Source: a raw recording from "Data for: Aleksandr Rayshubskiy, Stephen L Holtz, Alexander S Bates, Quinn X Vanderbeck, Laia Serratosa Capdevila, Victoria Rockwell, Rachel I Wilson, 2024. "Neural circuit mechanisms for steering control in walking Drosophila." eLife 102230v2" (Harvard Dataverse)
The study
The work concerns neural control of steering in walking flies. This part of the deposit holds 177 volumetric two-photon trials of the central complex, from four experimental and four control flies.

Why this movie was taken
It is one routine trial, experimental fly 23, trial 13, from a set apparently made to activate P-EN1 neurons while imaging E-PG compass neurons. From file labels (inferred), E-PG neurons carry the calcium indicator GCaMP6f and P-EN1 neurons the ATP-gated channel P2X2; controls lack the P-EN1 driver. The fly is probably tethered on a ball; walking is not shown. Top: green is channel 1 (inferred GCaMP6f), magenta the red detector (source unknown). Bottom: green dF/F of the same field, black-red-yellow-white for 0 to 2.2, relative to each pixel's 20th percentile. The neuropil, orientation and scale are not given. 250 frames, 0.2421 s each, cover 0 to 60.5 s. Inferred pump puffs: 2.8, 12.4, 22.1, 30.9 and 47.6 s; substance (presumably ATP), dose and site unrecorded. Each frame averages 3 volumes of 16 planes, so depths overlap; it is smoothed and not motion-corrected, so brain movement can alter dF/F, and faint mottling may be noise.

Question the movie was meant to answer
Does calcium signal in the imaged neurons change in level or position during the trial, and is any change related in time to the puffs?

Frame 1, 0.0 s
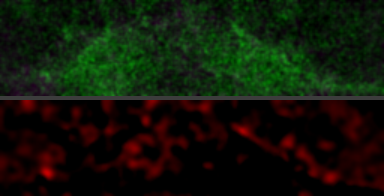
E-PG neurons are the fly's compass cells. In other work, each links a wedge of the ellipsoid body, a ring, to a glomerulus of the protocerebral bridge, and together they hold one bump of activity in the ring that tracks heading. P-EN neurons receive E-PG output in the bridge, combine it with turning signals, and project back to the ellipsoid body with an angular offset, so they push the bump around as the fly turns (PMC5440168). Here P-EN1 cells probably carry P2X2, a cation channel that flies' own neurons are not known to need and that ATP opens. A puff should depolarize them, and if they drive E-PG cells, the GCaMP6f calcium signal should rise or shift.

The first puff is still 2.8 s away, so this is unstimulated activity. Resting GCaMP6f marks two broad lobes joined around a dimmer centre, with a tract leaving one side. Recordings from other flies in this set show a ring around a dark centre in the same kind of view, so this is probably the ellipsoid body with part of the ring cut off. Calcium is near baseline: dF/F is low and scattered, with no compact peak inside either lobe that I would call a bump. The strongest streak follows one lobe's upper border, where slight brain movement could mimic a calcium rise.

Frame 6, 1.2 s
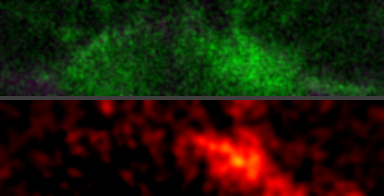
Neurons in one lobe have become active on their own: GCaMP6f calcium starts to climb inside it at about 1.0 s and rises sharply by 1.2 s, to roughly double baseline at its core. The first inferred puff is still about 1.6 s away, so if that timing is right, ATP on P-EN1 cells cannot be the cause. The signal fills the lobe's interior and extends toward the midline, and raw fluorescence brightens there too, so this looks like real calcium entry rather than the border shifts seen earlier, though the brain is drifting slightly at this time and could add to it.

If these are E-PG cells, a burst of spikes in a subset is probably loading them with calcium, perhaps as the bump forms or moves here with a turn, but walking is not shown. The opposite lobe stays near baseline, as expected for a single bump in the ellipsoid body. In the bridge, one bump would appear as two, one on each side (PMC5440168).

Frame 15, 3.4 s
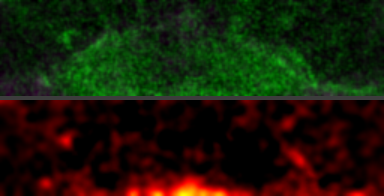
The active neurons reached peak calcium at about 1.7–1.9 s, then quieted: their signal was clearly falling by 2.4 s, under half its peak by 2.7 s and had gone by 3.2 s. Most of that fall precedes the inferred puff at 2.8 s, so ATP probably did not start it. More likely these cells fired less, and pumps and buffers cleared calcium while GCaMP6f let go of it.

After the puff, a different group lights up: GCaMP6f begins to rise at the cut-off midline edge between the lobes by about 3 s and has roughly doubled there by 3.4 s, while the earlier site is at baseline. P2X2-driven P-EN1 cells may have recruited E-PG cells there, moving the bump toward the cut-off side of the ring. The brain did drift between about 1 and 2.7 s, but the lobes' borders hold still while the patch grows, so a sideways push by the puff is an unlikely cause; depth movement is not excluded. A thin process along the active lobe's flank brightens with the patch and is probably a neurite of the same cells. One puff cannot rule out a spontaneous move of the bump.

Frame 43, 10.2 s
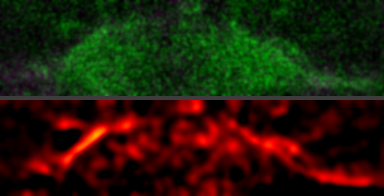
Neurons in the lobe farther from the side tract have fired in three waves, each weaker than or similar to the last. The midline-edge patch held until about 4.1 s and faded by 4.6 s, as GCaMP6f calcium rose faintly in this lobe. By 4.9 s the far lobe was strongly active, reaching well over double baseline at 4.9–5.1 s, but it was almost quiet again by 6.1 s. Weaker waves followed at about 7.0–7.5 s and 9.0 s. GCaMP6f normally falls within about a second once spiking stops, so these are probably separate bouts of firing.

The sequence starts about 2 s after the 2.8 s puff and follows directly on the midline-edge patch, with the near lobe (beside the tract) close to baseline until about 9 s. If these are E-PG cells, the bump probably went from the near lobe round the cut-off side of the ring to the far lobe. P2X2-driven P-EN1 cells may have pushed it, or the fly may have turned on its own; the earlier spontaneous burst keeps both open. The later waves sit progressively nearer the upper midline, so the bump may be creeping on around the ring.

By 10.2 s the far lobe's interior is back near baseline, before the next puff. Thin streaks now trace both lobes' upper borders and the side tract together as the whole brain shifts, by about a tenth of the lobes' visible height, so these streaks are movement rather than firing.

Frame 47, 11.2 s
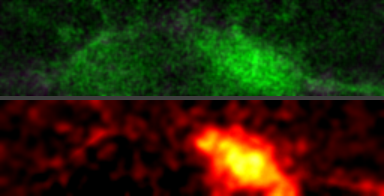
E-PG neurons, if these are the imaged cells, have fired a strong burst in the lobe nearest the side tract. Both lobes' cores stay near baseline through 10.9 s, with only faint signal across the upper midline and the near lobe's midline side. GCaMP6f calcium then jumps by 11.2 s to well over double baseline at the core and fills the lobe from near the midline toward the tract. The lobe's raw fluorescence brightens too, so firing explains this better than movement, although the border streaks fade at the same time as the brain settles back.

The opposite lobe, active until about 9 s, dims slightly. One lobe active while the other is quiet fits a single bump that has relocated, since ring models use inhibition to suppress competing bumps. The faint signal during the gap suggests that a weakened bump crossed the upper midline from the far lobe, though the large movement at that moment makes this uncertain.

The next inferred puff is 1.2 s away, so this burst is probably spontaneous, perhaps linked to a turn. The first burst also led its puff by 1–2 s, however, so the inferred puff times could be late.

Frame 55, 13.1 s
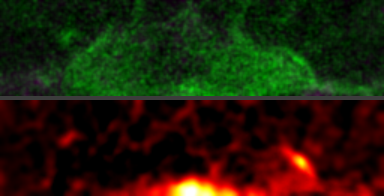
The compass neurons have switched which group is active, and this time the switch follows the inferred puff closely. Cells in the lobe nearest the side tract held very high calcium from 11.4 to 12.4 s, a plateau that implies continued firing. By 12.9 s, within about half a second of the 12.4 s puff, their GCaMP6f signal had collapsed to about a quarter, while cells at the cut-off midline edge, already rising at 12.6 s, had lit up strongly; that patch is stronger still at 13.1 s.

The same site lit up after the first puff, so ATP-driven P-EN1 cells may be exciting E-PG cells there, with inhibition silencing the old bump. The close timing weakens my suggestion that the inferred puff times are late.

An arc-shaped process beside the tract also brightens by 13.1 s, making the lobe's outline seem to bulge. The lobes' borders and the tract otherwise stay in place through the switch, so this is more likely a neurite of the newly active cells than brain movement. Movement in depth, and a spontaneous turn, are still not excluded after two repeats.

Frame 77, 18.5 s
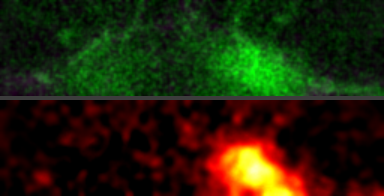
The compass neurons at the midline edge quieted within about 3 s of the 12.4 s puff, and cells in the lobe nearest the side tract later fired again. The midline patch stayed at its peak to about 13.6 s, had lost nearly half its signal by 14.3 s and was gone by 15.5 s, and the arc beside the tract dimmed with it. The lobes' borders stayed in place throughout, so this shared fading fits cells and their neurites falling silent together, not brain tissue settling back. As the patch faded, the lower edge of the far lobe brightened weakly at 14.5–15 s.

Both lobes then stayed near baseline from 15.8 to 17.5 s, when the bump may have been weak or on the cut-off side of the ring. A strong far-lobe bout like the one after the first puff did not recur, which weakens its link to ATP.

By 18.5 s, GCaMP6f calcium in the near lobe more than doubles, mostly in its lower part next to the cut-off edge. Its outline stays steady, so renewed E-PG firing is likelier than movement. The previous puff was 6 s ago and the next is 3.6 s away, so the bump probably returned spontaneously, perhaps from the cut-off side. This longer lead further weakens my late-timing idea.

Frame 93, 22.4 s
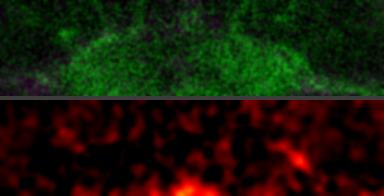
The compass neurons in the lobe nearest the side tract paused briefly at about 19.0 s, then fired their strongest burst so far, and quieted before the puff. GCaMP6f calcium filled the lobe and passed the top of the dF/F scale near 19.7 s. The side tract and a thin process above the lobe rose with it, so these are probably neurites of the same active cells. The opposite lobe stayed near baseline, as expected for one bump. Calcium then fell from about 20.3 s, first on the lobe's midline side, and was weak by 21.6 s, half a second before the 22.1 s puff, so ATP did not start this decline.

By 22.4 s, the midline-edge patch has appeared for a third time, rising clearly within about 0.3 s of the inferred puff. This repeat strengthens the link to the puff, and P-EN1 drive onto E-PG cells there remains possible. However, the edge was already faintly active at 21.8–22.1 s, so the bump may have been heading that way before the puff. The arc beside the tract brightens in the same frame while the lobes' borders stay in place, so it again looks like a neurite of these cells, and sideways movement is an unlikely source of the patch.

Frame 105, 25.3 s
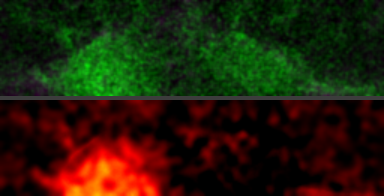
The compass neurons' activity appears to have passed from the midline edge to the far lobe, as it did after the first puff. GCaMP6f signal at the midline edge stayed very high to 23.3 s, then had largely gone by 23.8 s as a faint rise began in the far lobe. That lobe was strongly active at 24.1–24.3 s, about 2 s after the puff, while the near lobe stayed near baseline. If these are E-PG cells, one bump may be rotating around the ring by way of its cut-off side, perhaps driven by P2X2-activated P-EN1 cells or by a turn.

The arc beside the near lobe faded with the midline patch, as expected for a neurite of those cells. The far-lobe signal brightens the lobe's interior, favouring real firing. It fell steeply at 24.8 s and returned by 25.3 s: perhaps two bursts, or a brief shift in depth.

This bout now follows two of three puffs, with nearly the same delay as the first, partly restoring the ATP link I weakened at 18.5 s.

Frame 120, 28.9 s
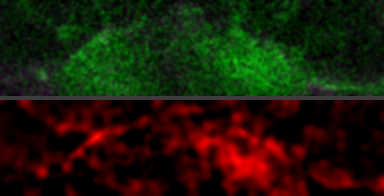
The far-lobe neurons stop firing and activity begins to return to the lobe nearest the side tract. Far-lobe GCaMP6f calcium is still high at 25.8 s, has halved by 26.5 s and is faint by 27.2 s, so this bout ended about 5 s after the puff. As it fades, weak signal lies nearer the upper midline at about 26–27 s, and near-lobe calcium then rises modestly by 28.9 s. Its raw fluorescence brightens too, which favours firing. The thin streak along the far lobe's upper border from 27.7 s coincides with a small brain shift.

The next puff is 2 s away, so ATP is unlikely to have started this rise. The near lobe has now become active before each puff so far. If these are E-PG cells, puffs may displace the bump and it later returns: in other work, flies whose virtual scene is jumped often turn back toward their goal (PMC10881397). Here the weak signal suggests that the bump carries on across the upper midline instead of retracing its path. Walking is not shown, so a compensatory turn is only a guess.

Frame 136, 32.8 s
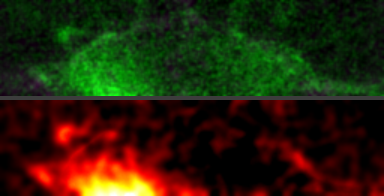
The compass activity has again passed from the lobe nearest the side tract, through the midline edge, to the far lobe. Near-lobe GCaMP6f calcium peaked around 30 s and was already falling by the 30.9 s puff, so ATP probably did not start that decline. By 31.3 s the lobe was near baseline and the midline-edge patch had appeared for the fourth time. By 32.8 s strong signal fills the lower far lobe, along with its small neighbouring processes, probably neurites of the same cells.

The arc beside the near lobe brightens with the patch while the lobes' borders stay in place, and the signal then moves on into the far lobe, whose raw fluorescence brightens. Real firing therefore explains the sequence better than movement.

Far-lobe activity now follows three of four puffs, each time about 2 s after the puff, strengthening the ATP link. If these are E-PG cells, P2X2-driven P-EN1 input at a fixed site may pull the bump first to the same place, the midline edge, each time; a turn remains possible.

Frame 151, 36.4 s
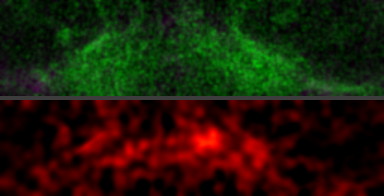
The compass neurons in the far lobe keep firing for about two seconds, then quieten as activity moves on across the upper midline. Their GCaMP6f calcium spreads from the lower edge up through the lobe by 33.5 s, dips by about a third at 34.0 s, recovers at 34.5 s, and is weak by 36.0 s, about 5 s after the puff. The dip is shallower than the one at 24.8 s and could be a pause in firing or a brief depth shift. The small processes beside the lobe fade with it, supporting my view that they are neurites of the same cells.

By 36.4 s, calcium appears across the upper midline and into the near lobe, whose raw fluorescence also brightens. If this is an E-PG bump in a ring, it seems to be completing a rotation rather than retracing its path, as the weak signal at 26–27 s also suggested. The signal is modest, but the lobes' borders are almost steady, so movement is unlikely to have made it. The next puff is 11 s away, so no new puff explains it.

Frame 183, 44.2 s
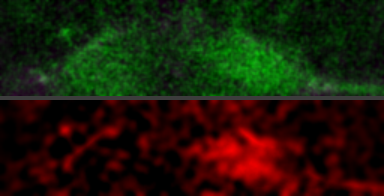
The compass neurons are changing state with no puff to drive them: the last was over 5 s earlier and the next is at 47.6 s. The activity at the upper midline moves on into the near lobe, which holds a modest bout at 36.7–37.4 s while the upper midline fades, and both lobes are near baseline by 39.1 s. This continuous sweep from far lobe to near lobe supports the full-rotation idea from 36.4 s.

A faint rise along the far lobe's cut-off lower edge at 40.3 s gives way to a near-lobe burst by 41.5 s, with GCaMP6f nearly doubling at the core. By 43.0 s the near lobe is quiet and the far lobe's edge is faintly active; by 43.5–44.2 s the near lobe has returned, slightly more weakly. If these are E-PG cells, the bump may be swinging back and forth, perhaps partly outside the field, as the fly turns.

Raw near-lobe fluorescence brightens with both bouts, favouring firing, though small brain shifts at these times contribute the far-lobe border streaks. Such unprompted switching means that puff-aligned shifts need consistent timing to count as ATP effects.

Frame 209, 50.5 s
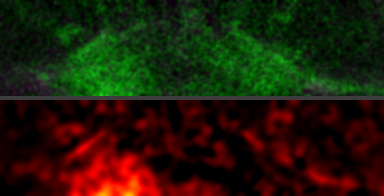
The compass neurons changed their active group three times in about three seconds around the last puff. Near-lobe cells were almost quiet at 45.2 s, then fired increasingly from 46.4 s. By 48.0 s, within 0.4 s of the 47.6 s puff, their calcium had collapsed and the midline-edge patch had appeared for the fifth time in five puffs, reaching its peak at 48.4 s. That consistency strengthens the puff link. This time streaks along both lobes' borders and the tract show that the brain did shift, from about 47.5 to 49 s. A larger shift in the same direction at 10.4 s brought no patch into view, however, so ATP-driven P-EN1 input is the likelier cause.

What follows is new: near-lobe cells fire very strongly by 49.6 s, with GCaMP6f close to the top of the scale and raw fluorescence bright, then are nearly silent by 50.5 s as the far lobe lights up. If these are E-PG cells, the bump probably snapped back before jumping away, perhaps with a turn. Far-lobe activity now follows four of five puffs, but this detour shows that it is not an automatic next step. The midline edge remains the one place reached after every puff.

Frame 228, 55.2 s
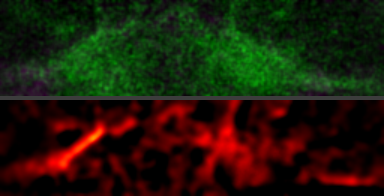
The compass neurons in the far lobe complete their bout and fall quiet. Their GCaMP6f calcium peaks around 51.3 s, filling the lobe and brightening its raw fluorescence, then weakens by 52.0 s. At 52–53 s a faint remnant lies toward the midline side, and by 53.7 s the interior is at baseline, about 6 s after the puff. A decline over some two seconds is slower than GCaMP6f decay alone, so firing probably tapered off, with the weakening activity drifting toward the upper midline as in earlier bouts.

Neither lobe then holds a clear bump through 54.4 s; if these are E-PG cells, it may be weak or outside the field. By 55.2 s modest calcium appears in the near lobe's midline side, with brighter raw fluorescence there, hinting that its cells are firing again after the activity crossed the upper midline. However, the brain is shifting strongly, with streaks on the far lobe's border and the side tract, so movement contributes and I would not yet call this the bump's return.

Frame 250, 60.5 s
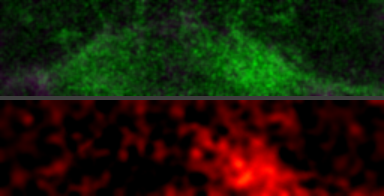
The compass neurons in the lobe nearest the side tract become active again, without a puff, after a long quiet period. The modest rise at 55.2 s lasted until about 56.4 s and had gone by 56.9 s as the border streaks weakened; movement probably added to it, but a weak real bout is possible. Both lobes then stay low through 59.5 s, apart from a brief faint signal on the far lobe's lower edge near 57 s. By 60.5 s, near-lobe GCaMP6f has nearly doubled at its core and its raw fluorescence is brighter, while the far lobe's streak has disappeared, which favours firing. If these are E-PG cells, the bump may have been weak or outside the field before re-forming here, perhaps with a turn.

The last puff was 13 s ago, so this is probably spontaneous. Across the trial, the midline-edge patch rose within about half a second of all five puffs and reached this strength at no other time, and strong far-lobe activity followed four. The lobes' borders held still for the first four patches, and larger shifts away from the puffs produced none, so sideways movement does not explain it. That supports a puff effect, but only puffed controls lacking the P-EN1 driver could show that P-EN1 cells carry it.

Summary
In other work, E-PG neurons hold one calcium bump in the ellipsoid body that tracks heading, and P-EN neurons push it around as the fly turns (PMC5440168). The field here probably shows part of that ring, with the rest cut off. If these are E-PG cells, one bump seems to move among the two lobes, the cut-off midline edge and the upper midline, and sometimes fades or leaves the field. The lobes were rarely strongly active together, as expected if competing bumps are suppressed. Near-lobe cells (beside the side tract) fired without a puff as likely cause, first at 1.2 s, strongly at 11.2–12.4 s, around 19.7 s and near 30 s, and again near 37, 41.5, 44, 46–47 and 60.5 s. After each inferred puff, the midline edge lit up within about half a second. Far-lobe cells then fired strongly after four puffs, starting about 2 to 2.5 s later: at about 5 s (with weaker waves to 9 s), 24–26, 32–35 and 50–52 s. After the 12.4 s puff there was only a weak signal on the far lobe's lower edge. The far-lobe bouts tended to fade toward the upper midline, most clearly at 36–37 s, when activity crossed into the near lobe. Raw fluorescence brightened with the large bouts, which favours firing. The brain moved clearly near 2, 9–11, 47.5–49 and 53–56 s, but its outline held still while the first four midline-edge patches grew.

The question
Yes for change and timing, not for the mechanism. Calcium clearly changes in level and position: compare the near lobe at 11.2 s with the far lobe at 25.3 s. Some changes are linked in time to puffs. The midline-edge patch followed all five (3.4, 12.9, 22.4, 31.3 and 48.4 s) and was never so strong at other times, and far-lobe activity followed four, though after the last puff the near lobe fired first (49.6 s). Sideways movement does not explain the patch, since larger shifts at other times produced none; depth movement is not excluded. In two other experimental trials, fly 19 trial 15 and fly 22 trial 8, signal also rose at one repeated place in the ring within about 1.5 s of every inferred puff. Near-lobe bouts at 41.5 and 60.5 s show that change also occurs without puffs. P-EN1 drive is therefore a good candidate, but puff times are inferred, walking is not shown, and the control trials offered have no logged puffs, so they cannot be aligned.

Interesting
1. After puffs, activity tended to go from the near lobe through the cut-off edge to the far lobe, and then toward the upper midline, as if the bump completed a turn of the ring instead of retracing its path. The sweep at 36–37 s is clear; those at about 9–11, 26–29 and 52–55 s are faint. Confidence is moderate. Image the whole ring and compare with walking.

2. Near-lobe cells were active shortly before all five puffs and returned repeatedly. The fly may prefer one heading, or puff timing may have depended on its state. Confidence is low, since bouts also occurred away from puffs. Compare walking records and puff timing across trials.

3. An arc beside the side tract brightened with every midline-edge patch, while the lobes' borders mostly stayed put. It looks like a neurite of the cells that respond to the puff, not brain movement. Confidence is moderate. Separate the planes and trace the process.

4. Neither lobe held a clear bump for seconds at a time (15.8–17.5 and 56.9–59.5 s). The bump may weaken, perhaps when the fly stands still (in other work, more forward walking went with a stronger bump, PMC5440168), or sit outside the field. I am fairly sure of the quiet, but not its cause. Image the whole ring while tracking walking.

